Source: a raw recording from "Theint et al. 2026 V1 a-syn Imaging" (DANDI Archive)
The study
Lewy body dementias involve alpha-synuclein aggregates in cortical neurons and impaired visual perception. The authors inject primary visual cortex (V1) of Thy1-jRGECO1a mice with alpha-synuclein pre-formed fibrils, which seed aggregates, or a control solution, and image the awake mice through a cranial window over the following months.

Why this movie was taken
It is one of many recordings, with a black screen or drifting gratings, used to follow neuronal activity over time. Mouse 598, awake and head-fixed before a black screen, 1 month after injection; the file does not say which injection. Two-photon imaging of upper-layer V1. jRGECO1a brightens when neurons and their processes fire; it does not show aggregates. Left: fluorescence. Right: rise above each pixel's baseline (30th percentile of this clip), black 0% to white +70%; faint flickering grain is photon noise. Pixels 1.1 µm. The clip is 59.6 s from a longer recording made at 10 frames/s, four raw frames averaged per frame (0.4 s apart), so fast events are blurred. Frames were rigidly aligned (largest shift 16 raw pixels); motion in depth remains and can mimic brightness changes. Bleaching is uncorrected.

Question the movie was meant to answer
What spontaneous activity, if any, do V1 neurons and their processes show without a visual stimulus, where and when?

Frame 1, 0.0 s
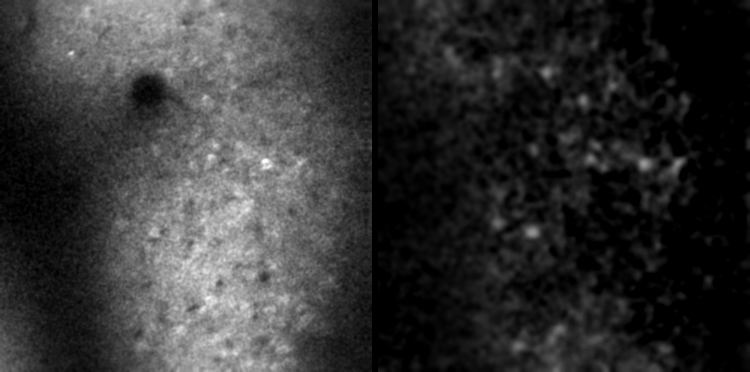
This is upper-layer V1 in an awake mouse: pyramidal neurons whose dendrites and axons interweave into dense neuropil, fed by blood vessels. The Thy1 promoter drives jRGECO1a in a subset of excitatory neurons. Spikes open voltage-gated calcium channels, calcium binds the sensor, and fluorescence rises quickly, then falls: in V1 of anaesthetised mice from Thy1-jRGECO1a lines, half-decay was 110-180 ms (PMC6181368). Each 0.4 s frame therefore reports mostly firing within that frame rather than single spikes. Without a visual stimulus, activity must come from ongoing recurrent, thalamic and state-related input; in other awake mice, running and arousal modulate it. Alpha-synuclein seeds could alter this drive, but the injection here is unknown and the sensor does not show aggregates.

Labelled neuropil fills most of the field. The round gap with a tapering branch is probably a penetrating vessel, and the broad dark bands probably the shadows of surface vessels. Small dark spots scattered through the neuropil may be unlabelled cell bodies or capillaries.

Activity is moderate: a handful of compact spots, some roughly soma-sized, stand out over a mild, patchy neuropil rise that is weakest along the right edge. The brightest are probably active cell bodies or dendrites cut in cross-section. Fine structure is slightly smeared, so the tissue may be moving, and one frame cannot separate firing from a shift in depth; transients that rise and decay independently of their neighbours would favour firing.

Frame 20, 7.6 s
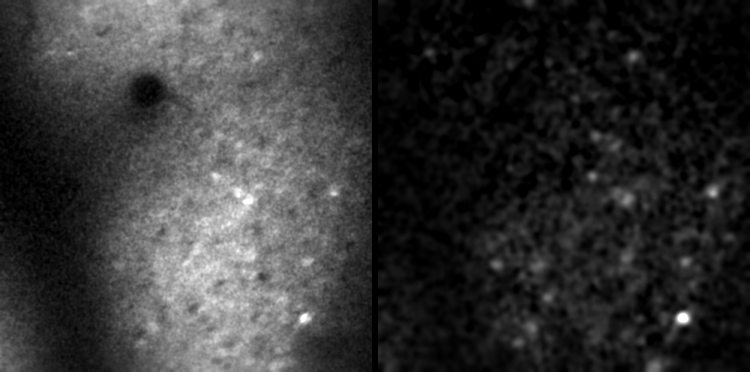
The network passes through an active episode, falls silent, then recruits neurons again. From 0.4 s a neuron below and to the side of the vessel stays bright until 2.4 s and fades over the next second. By 2.4 s many scattered, soma-sized spots brighten over a broad neuropil rise of about 12%; some look ring-shaped, as expected for a sensor excluded from the nucleus, so they are probably cell bodies. From 4.4 to 5.2 s almost nothing exceeds baseline, and neuropil sinks some 10% below its usual level across the field. By 6.4 s a partly different set is active.

Cells keep their own timing. The sensor's decay is too fast to hold one burst for two seconds, so the neuron bright from 0.4 to 2.4 s was probably spiking throughout. A lower-field neuron instead flickers: bright at 2.0-2.4 s, dim at 2.8 s and strongest at 3.6 s, which suggests separate bursts. A right-edge neuron holds from 5.6 to 7.6 s.

Shared recurrent input, or a fluctuation in arousal, probably sets these episodes; in other V1 recordings, neuropil activity is likewise coherent across the cortical surface (PMC5519560). The diffuse neuropil rise now is less certain, because the tissue smears at 6.8 and 7.6 s and a small depth shift probably contributes.

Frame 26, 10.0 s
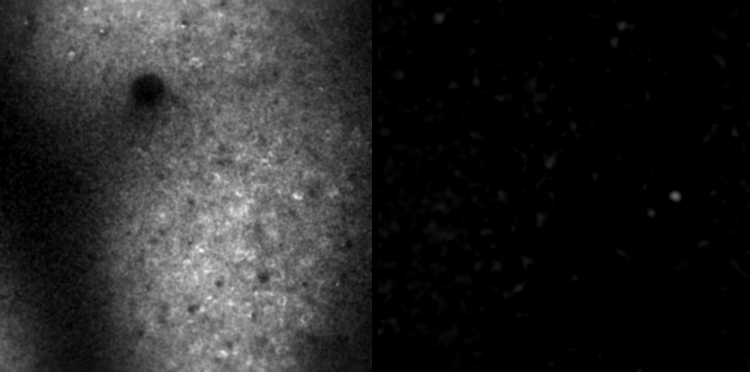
The active episode runs on for another second and a half, then the network falls nearly silent again. Neurons take turns: one ring-shaped neuron below and to the side of the vessel brightens at 8.0 s, peaks at 8.4 s and fades at 8.8 s as several neighbours light up; another, lower down, appears at 8.8 s, peaks at 9.2 s and is nearly gone by 9.6 s. Such staggered, single-cell transients fit brief spike bursts within a shared excitable state.

The neuropil, raised at 8.0 to 9.2 s, drops together with most cells by 9.6 s while ring-shaped somata and dark landmarks stay visible, so loss of shared synaptic drive is more likely than a large depth shift. One neuron stays modestly elevated at 9.6 and 10.0 s, showing the quiet is not absolute.

The brightest cell at 7.6 s falls to about a quarter by 8.0 s and rises again through 8.4 and 8.8 s in the same place. With half-decays of 110-180 ms in other Thy1-jRGECO1a mice (PMC6181368), a fall this size fits the end of one burst and the start of another, although the smeared 8.0 s frame leaves room for motion.

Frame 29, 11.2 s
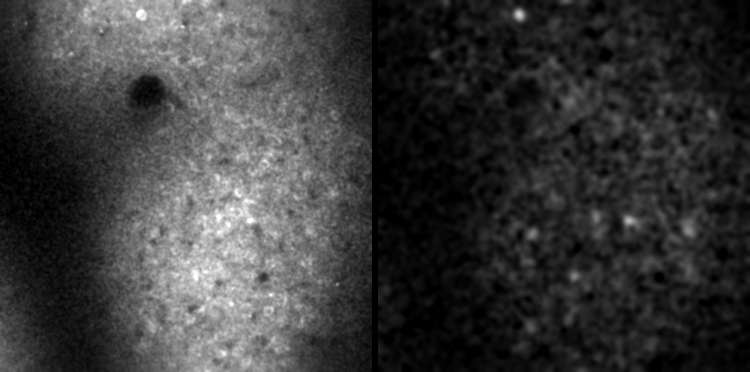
The network falls almost completely silent at 10.4 s, when the neuron still modestly elevated at 10.0 s returns to baseline, then re-enters an active state within about 0.8 s. At 10.8 s a neuron above the vessel begins to brighten, in the place where one fired at 2.0-2.4 s, while a faint, patchy neuropil rise appears mainly on the side away from the vessel. By 11.2 s that cell has roughly tripled its rise, a lower-middle neuron and several more soma-sized spots join it, and neuropil is raised by about 10% over most of the labelled tissue.

Somata brightening on their own schedule over a field-wide rise fit firing, and the neuropil probably reports calcium in many dendrites and axons sharing recurrent or arousal-linked input. Fine landmarks hold through the quiet frame and the onset, so a depth shift is an unlikely main cause. The cell above the vessel, building over two frames and bright well above its surroundings, is the most convincing active neuron.

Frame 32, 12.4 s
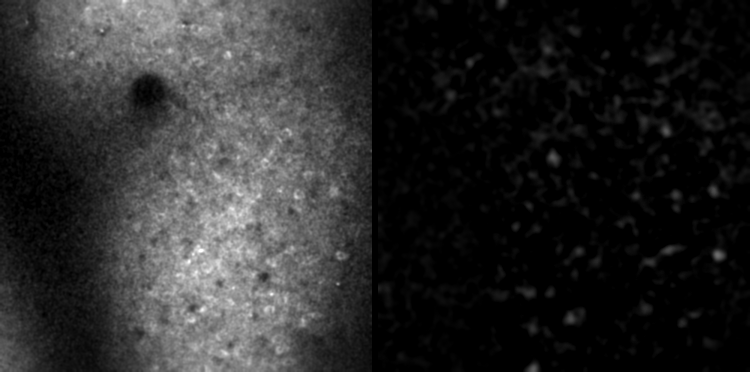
The active episode moves to other neurons, then collapses again. The lower-middle neuron fades at 11.6 s but lingers at 12.0 s, while two neurons toward the right edge light up as the neuropil stays raised. One peaks at 11.6 s and fades; the other keeps rising to become the brightest at 12.0 s, probably through a burst of spikes. It lies where a right-edge neuron fired from 5.6 to 7.6 s, so this cell is probably active again. By 12.4 s it is only faintly elevated and most neuropil is at baseline. A ring-shaped neuron below it, visible above baseline from 12.0 s, remains elevated, so the quiet is again incomplete.

Staggered timing within a shared rise and fall still fits brief recruitment by recurrent or arousal-linked input. The fall at 12.4 s is about what this fast-decaying sensor should show once spiking stops, and fine landmarks hold steady, so it needs no depth motion. The cell above the vessel fades over about a second, from 11.2 to 12.0 s, as firing wanes. A spot just below the vessel builds at 11.6 s, peaks at 12.0 s and is gone by 12.4 s, probably one more short burst.

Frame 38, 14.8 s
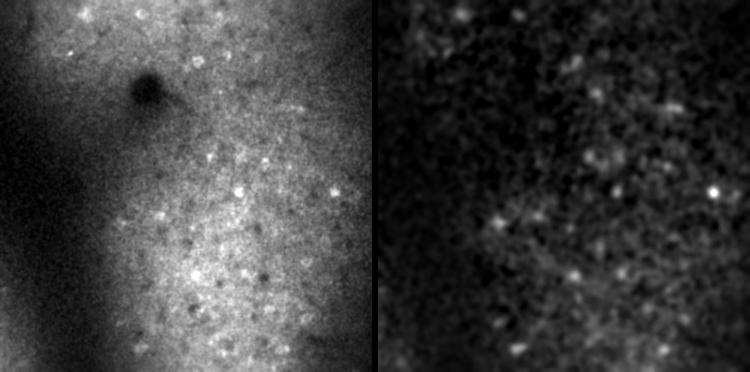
The network goes through a brief population episode, then a phase when a few neurons fire strongly with little shared drive. At 12.8 s scattered somata brighten with a mild neuropil rise. Most soon dim, but one mid-field neuron holds to 13.2 s and fades by 13.6 s, and another, up and to the side of the vessel, follows a similar course. Such gradual decay fits firing that tapers off over successive frames.

At 14.0 s the ring-shaped neuron below and to the side of the vessel that peaked at 8.4 s becomes the brightest again in the same place while most neuropil stays near baseline, then declines over the next two frames as two neighbours linger. The right-edge neuron of 12.0 s, modestly raised at 13.6 s and weaker at 14.0 s, jumps at 14.4 s and stays bright at 14.8 s. These are probably repeated spike bursts, showing that strong somatic firing need not accompany a widespread neuropil rise.

By 14.8 s neuropil and many other spots brighten, most in the lower field. Shared drive may be returning, but the tissue smears at 14.4 s and landmarks are still displaced at 14.8 s, so motion probably contributes. The neurons already seen firing in the same places are the safer evidence.

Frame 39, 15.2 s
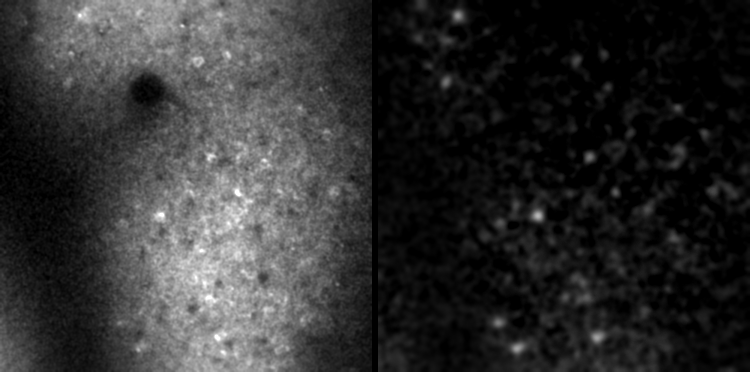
The network leaves the broad rise of 14.8 s, and the neuropil falls back toward baseline, least completely in the lower field. A few neurons go against this trend. One below the vessel, modestly raised at 14.8 s, is now among the brightest, and another stands out near the bottom of the field. A nearby lower cell and one above the vessel stay elevated through both frames. If these are spike bursts, firing is again selective while shared drive is weak.

The right-edge neuron drops from brightest to weakly raised in 0.4 s, leaving a faint ring. That is two or more half-decays of this sensor in other Thy1-jRGECO1a mice (110-180 ms, PMC6181368), so the end of its burst is enough to explain the drop. Depth motion probably accounts for part of the wider change, because fine landmarks shift back as the smear of the previous frames clears: a mid-field cell changes shape and the vessel's branch sharpens. The cells that hold across both frames are therefore the better candidates for continued firing, though not proof.

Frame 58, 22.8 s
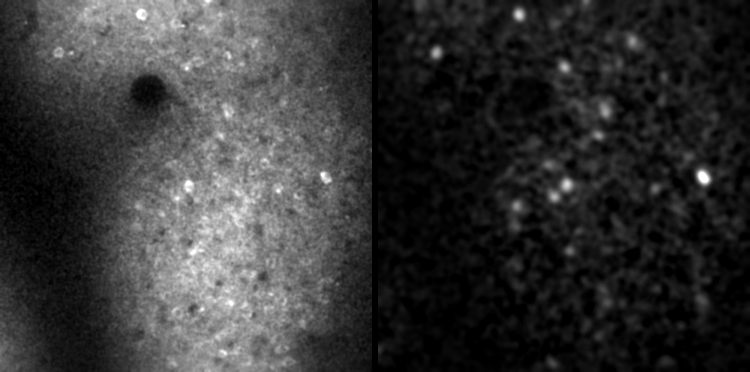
The network settles into sparse firing, then recruits neurons locally and finally more widely. At 16.4 s the lower cells active at 15.2 s are back near baseline and only a few right-sided somata stand out; by 18.0 s the field is almost silent. At 19.2 s several somata brighten across the middle and right of the field while most neuropil stays low, suggesting selective firing without strong shared drive. At 20.4 s the pattern reverses: neuropil is mildly raised, most on the right, and somata are weaker, then it falls at 21.2 s as one mid-field neuron stands alone.

At 22.0 s a handful of lower-field neurons brighten together, and by 22.4 s neuropil rises about 10% across the field, so shared recurrent or arousal-linked input has probably returned. At 22.8 s scattered neurons on both sides of the vessel are elevated over what remains of that rise. A right-edge neuron is the brightest, perhaps in a burst. A mid-field neuron below the vessel, raised at 17.6 s, is bright again in the same place; otherwise the active set largely changes. Fine landmarks stay steady after 15.6 s, so repeated firing and a real change of active neurons are more likely than depth motion.

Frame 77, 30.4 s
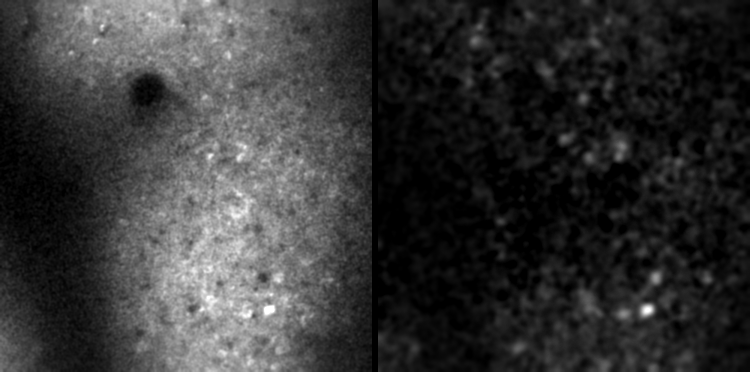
The network drops out of the 22.8 s episode into several seconds of sparse firing, and broader activity returns only at the end. A neuron above the vessel, where one fired at 11.2 s, stays bright through 23.6 s, but at 24.0 s most somata are back near baseline, with a weak neuropil rise left mainly on the right. A mid-field neuron peaks at 24.8 s and fades at 25.2 s beside a close neighbour, over almost silent neuropil. From 26.0 s an upper-field neuron right of the vessel builds for over a second, peaks at 27.2 s and fades at 27.6 s, which suggests a lengthening run of spikes.

At 28.0 s the mid-field neuron below the vessel that was bright at 22.8 s lights up again in the same place, well above anything else; it is weaker at 28.4 s and gone by 29.2 s. Nearby dark landmarks hold still, so this is good evidence of a repeated spike burst, probably driven by selective input rather than a network-wide event.

At 30.0 s neuropil rises abruptly, most in the lower field, and many lower and right-sided somata light up. The frame is smeared, so motion contributes. By 30.4 s the rise is fading, yet a lower-field neuron is brighter still, which favours firing for that cell.

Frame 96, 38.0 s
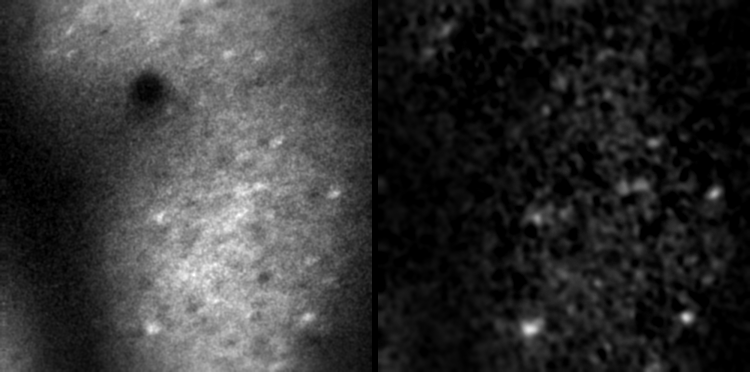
The network alternates between near silence and brief recruitment, then becomes more active as the animal probably moves. The lower-field rise of 30.4 s is gone by 31.6 s, when isolated neurons stand out, and at 32.8 s little exceeds baseline although ring-shaped somata remain visible. From 33.6 to 34.8 s neurons on both sides of the vessel light up over a neuropil rise, strongest in the upper field by 34.4 s, so recurrent or arousal-linked input has probably returned. Two neurons above and to the side of the vessel stay bright for two frames.

By 35.6 s that drive has lapsed, yet two neurons, one mid-field and one lower, stand out against silent neuropil. The mid-field one lies where the ring-shaped neuron fired at 8.4 and 14.0 s; it was bright at 31.6-32.0 s but not at 32.8 or 34.4 s, which suggests separate bursts driven by selective input.

The tissue smears at 36.0 s and the network recruits strongly at 36.4 s: lower-field neuropil rises and some eighteen somata light up, most of the 30.0 s set among them. Shared input may recall the same neurons, or movement may expose the same tissue plane. Activity declines by 36.8 s. At 38.0 s cells are smeared in one direction, so firing cannot yet be separated from displacement there.

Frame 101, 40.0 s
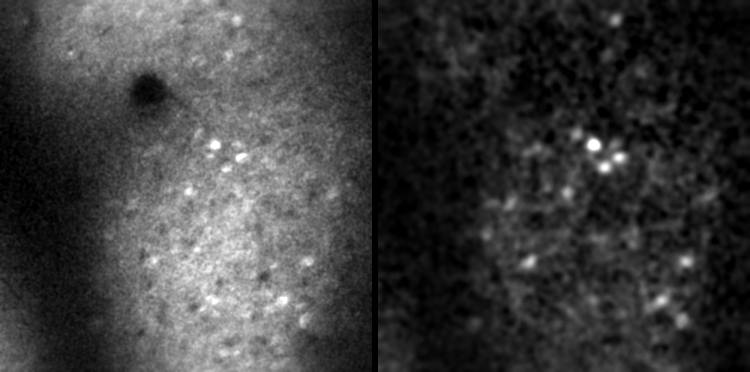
The network goes from an apparent silence during movement to broad recruitment, led by a tight local cluster of neurons. At 38.4 s almost everything drops below baseline, but somata and landmarks are heavily smeared, so tissue displacement explains this better than lost firing. A lower neuron remains bright in the same place from 38.0 to 38.8 s, so sustained firing is plausible; it then fades over two frames, as calcium clearance would predict.

At 38.8 s a neuron below and to the side of the vessel begins to brighten, in the place where one fired from 0.4 to 2.4 s. It strengthens through 39.6 s and stays bright at 40.0 s, while its immediate neighbour, where the ring-shaped neuron fired at 8.4, 14.0 and 35.6 s, peaks at 39.2 s and fades, and two others build by 40.0 s. This staggered timing fits bursts among cells sharing local input.

Neuropil is strongly raised from 39.2 to 40.0 s, about 10% across much of the field and more around mid-field, and scattered lower neurons join from 39.2 s. Movement-linked arousal may drive this recruitment. Several neurons active in the first seconds of the movie are active together again, either a returning ensemble or the same tissue plane exposed by movement.

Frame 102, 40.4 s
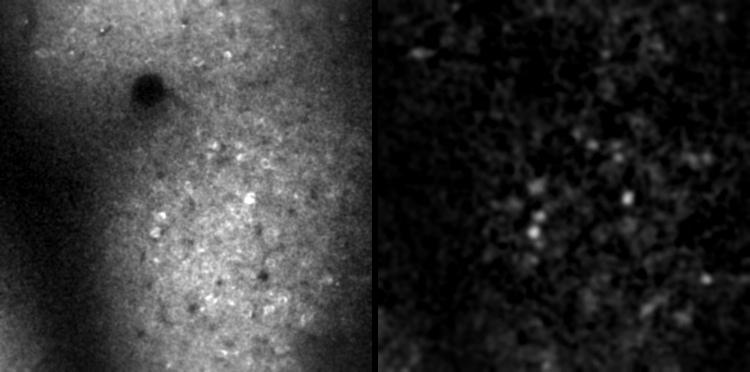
The network drops out of the recruitment of 40.0 s, and the activity that remains shifts to a few other neurons. In the tight cluster below and to the side of the vessel, the brightest cell and one neighbour fade to faint signals in the same places, while a third returns nearly to baseline. The lower neurons dim or disappear too, and most neuropil falls back toward baseline. This fits the end of a shared burst: with half-decays of 110-180 ms in other Thy1-jRGECO1a mice (PMC6181368), 0.4 s is long enough for most of the signal to clear once recurrent or arousal-linked drive lapses.

A mid-field neuron and a closely spaced pair nearer the large vessel shadow now stand out against quieter neuropil, perhaps through separate, selective bursts. Depth motion remains a real alternative for these new cells, because the tissue was still slightly displaced at 40.0 s and ring-shaped somata and small dark landmarks are newly distinct. They need to persist, or decay independently, before this counts as a true handover of firing.

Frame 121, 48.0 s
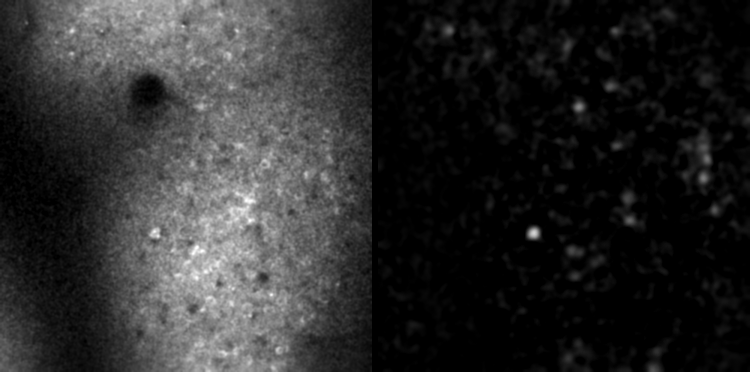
The network completes the handover with a burst of different mid-field neurons, falls quiet, passes through one broad episode and ends with a few selective bursts. At 40.8 s about eight mid-field somata are bright while neuropil in the lower and right field stays low, and none of the most active 40.0 s cells is among them. The mid-field neuron and the pair of 40.4 s are still elevated, then fade by 41.2-41.6 s. Fine landmarks hold steady from 40.4 to 41.2 s, so a real change of firing neurons is likely.

The field is almost silent at 42.4 s. At 42.8 s a few mid-field and right-sided neurons stand out, and at 44.0 s a lower neuron dominates, in the place where one was bright at 3.6 and 35.6 s; it strengthens at 44.4 s as others join.

From 45.2 to 46.4 s neuropil rises by 7-10% across the field and scattered somata brighten, including the same lower neuron, so shared recurrent or arousal-linked input has probably returned. A cell up and to the side of the vessel builds, peaks at 45.6 s and fades over the next two frames, which fits firing.

A right-edge neuron fires at 46.8-47.6 s and fades at 48.0 s. At 47.6-48.0 s one member of the 40.4 s pair is bright again in the same place without its partner, so repeated firing is likely.

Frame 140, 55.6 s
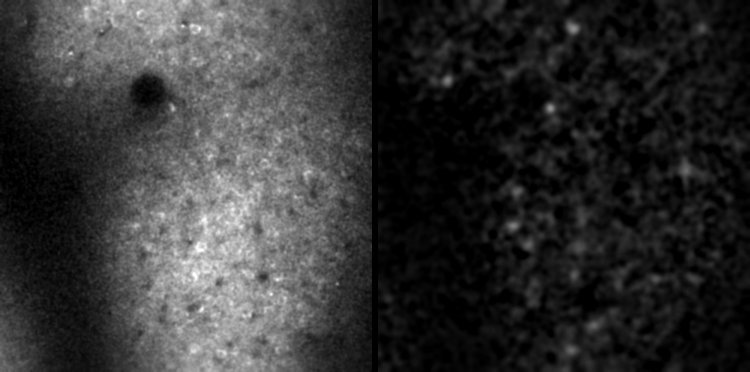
The network enters one of its stronger regional episodes, thins out, and ends in a diffuse state with few strongly active cells. At 49.2 s neuropil rises mainly in the lower field and several neurons there and toward the right edge become very bright, so shared input probably recruited this region most.

One lower neuron stays bright from 49.2 to 50.4 s, far longer than the sensor's decay, so continued spiking is likely. It falls to baseline by 51.6 s and fires again in the same place at 52.0 s. A mid-field neuron holds from 49.6 to 50.8 s and is the brightest at 50.4 s. A right-edge neuron drops sharply after 49.2 s, stays partly raised to about 51.6 s, is almost lost at 52.0 s and returns in place, peaking at 53.2 s, which suggests a second burst. Each cell thus leaves the shared episode on its own schedule.

At 53.6 s neuropil rises briefly across the field. At 54.4 s a few scattered neurons, two of them near the large vessel shadow, stand out against silent neuropil; the brighter one builds from 53.6 s to a peak at 54.8 s. By 55.6 s those two are faint while weak neuropil activity returns broadly. A cell beside the vessel branch fluctuates from 54.0 to 55.6 s in dim tissue, too noisily to separate firing from other causes.

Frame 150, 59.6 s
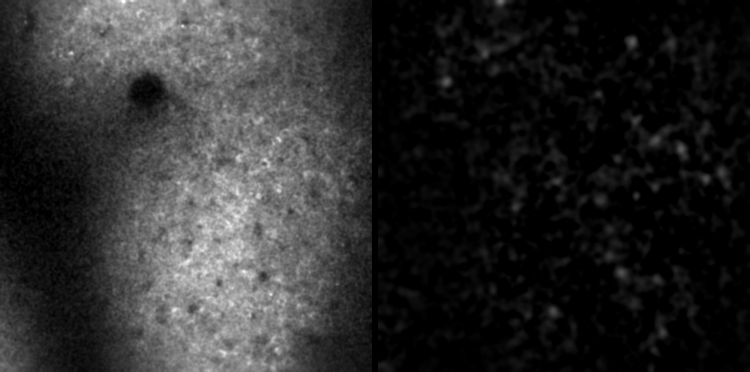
The network goes through a brief recruitment, a lull and a second selective bout, then ends nearly quiet. At 56.8 s neurons in the upper and right field brighten as neuropil begins a weak rise that peaks at 57.2 s, probably as shared input returns. Most are silent by 57.6 s, but the neuron beside the large vessel shadow that fired at 54.8 s, modestly raised at 56.8 s, becomes brighter; this independent timing favours a second burst.

The bright neuron in the upper field to the right of the vessel, active at 56.8-57.2 s, lights up again in the same place at 58.4 s, strengthens at 58.8 s and is faint by 59.6 s. A mid-field neuron below the vessel brightens alongside it while neuropil stays low, in the place where one fired at 17.6, 22.8 and 28.0 s, so repeated firing through selective input is likely.

The cell beside the vessel branch fades over 56.0-57.2 s while fine landmarks stay steady, so it may simply have stopped firing. Across this minute, sparse bursts and short shared episodes recur without lasting change, several neurons fire again and again in the same places, and nothing here identifies a seed effect.

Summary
Excitatory neurons in upper-layer V1 fire calcium-loading spike bursts. Recurrent, thalamic and arousal-linked input probably decides when they fire, while calcium clearance and sensor decay end each signal; in V1 of anaesthetised Thy1-jRGECO1a mice half-decay was 110-180 ms (PMC6181368), so a cell can go from bright to nearly dark within one 0.4 s frame. With the screen black, the network repeatedly moved between near silence (4.4-5.2, 10.4, 42.4 s), sparse bursts against quiet neuropil (14.0, 28.0, 44.0 s) and short episodes when many somata brightened, usually over a neuropil rise of about 5-12% (2.4, 22.4-22.8, 34.4, 40.0, 49.2 s). Membership often changed completely: the cells active at 40.0 s were replaced by others at 40.8 s. Other sets returned: most neurons active at 30.0 s were active again at 36.4 s, and several from the first seconds returned at 39.6-40.0 s. Some neurons outlasted their neighbours, one bright from 0.4 to 2.4 s and another from 49.2 to 50.4 s, suggesting continued spiking. Tissue smeared at 36.0 and 37.6-38.4 s, indicating movement, and broad recruitment with a staggered local cluster followed to 40.0 s. The network was nearly quiet at 59.6 s, as it had been at 12.4 s, so no lasting change appeared.

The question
The movie answers this partly. Spontaneous activity is present: sparse somatic bursts across labelled tissue, recurring every few seconds, with intermittent, weaker neuropil rises. The best evidence is activity that returns in place or builds and fades over several frames: the ring-shaped neuron near the vessel at 8.4, 14.0, 31.6-32.0, 35.6 and 39.2 s, the mid-field neuron at 17.6, 22.8, 28.0 and 58.8 s, the neuron above the vessel at 11.2, 23.6 and 34.4-34.8 s, and the upper-right neuron at 56.8-57.2 and 58.4-58.8 s. Shared activity is best supported where the neuropil rise is regional, as in the lower field at 49.2 s; the vessel is too dim to serve as a control. Individual dendrites and axons, single spikes and exact active-cell counts are unresolved. Motion compromises 0.0-0.4, 6.8-8.0, 14.4-14.8, 30.0 and 36.0-40.0 s; elsewhere fine landmarks are steady, though small depth shifts could escape notice. Neither the drive nor any alpha-synuclein effect can be identified here.

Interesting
1. Somatic firing and neuropil activity partly separate: a neuron is bright over quiet neuropil at 28.0 s, whereas neuropil is raised with weaker somata at 20.4 s, although across the minute they usually rise together. Neuropil may report wider or long-range input. Confidence is moderate. Neuropil-corrected traces, with axons and local dendrites labelled separately, would test this.

2. Groups of neurons return together: 11 of 14 active spots at 30.0 s reappear among 18 at 36.4 s, where about one would be expected by chance, and 9 of 12 at 0.8 s reappear at 39.6 s. In other awake mice, layer 2/3 ensembles recur in visual cortex (PMC8376248). Both pairs include frames near smeared tissue, so movement could instead expose the same plane twice. Confidence is high that the sets overlap and low that they are ensembles. Longer recordings with shuffled-timing controls and a calcium-insensitive label would distinguish these.

3. Broad recruitment at 39.2-40.0 s follows apparent movement. Movement-linked arousal could recruit these cells; in other mice, running first depolarises and then hyperpolarises V1 (PMC5883328). Residual depth shift could mimic part of this. Confidence is low. Many movement bouts aligned to running and pupil records, with volumetric imaging to correct depth, would test it.

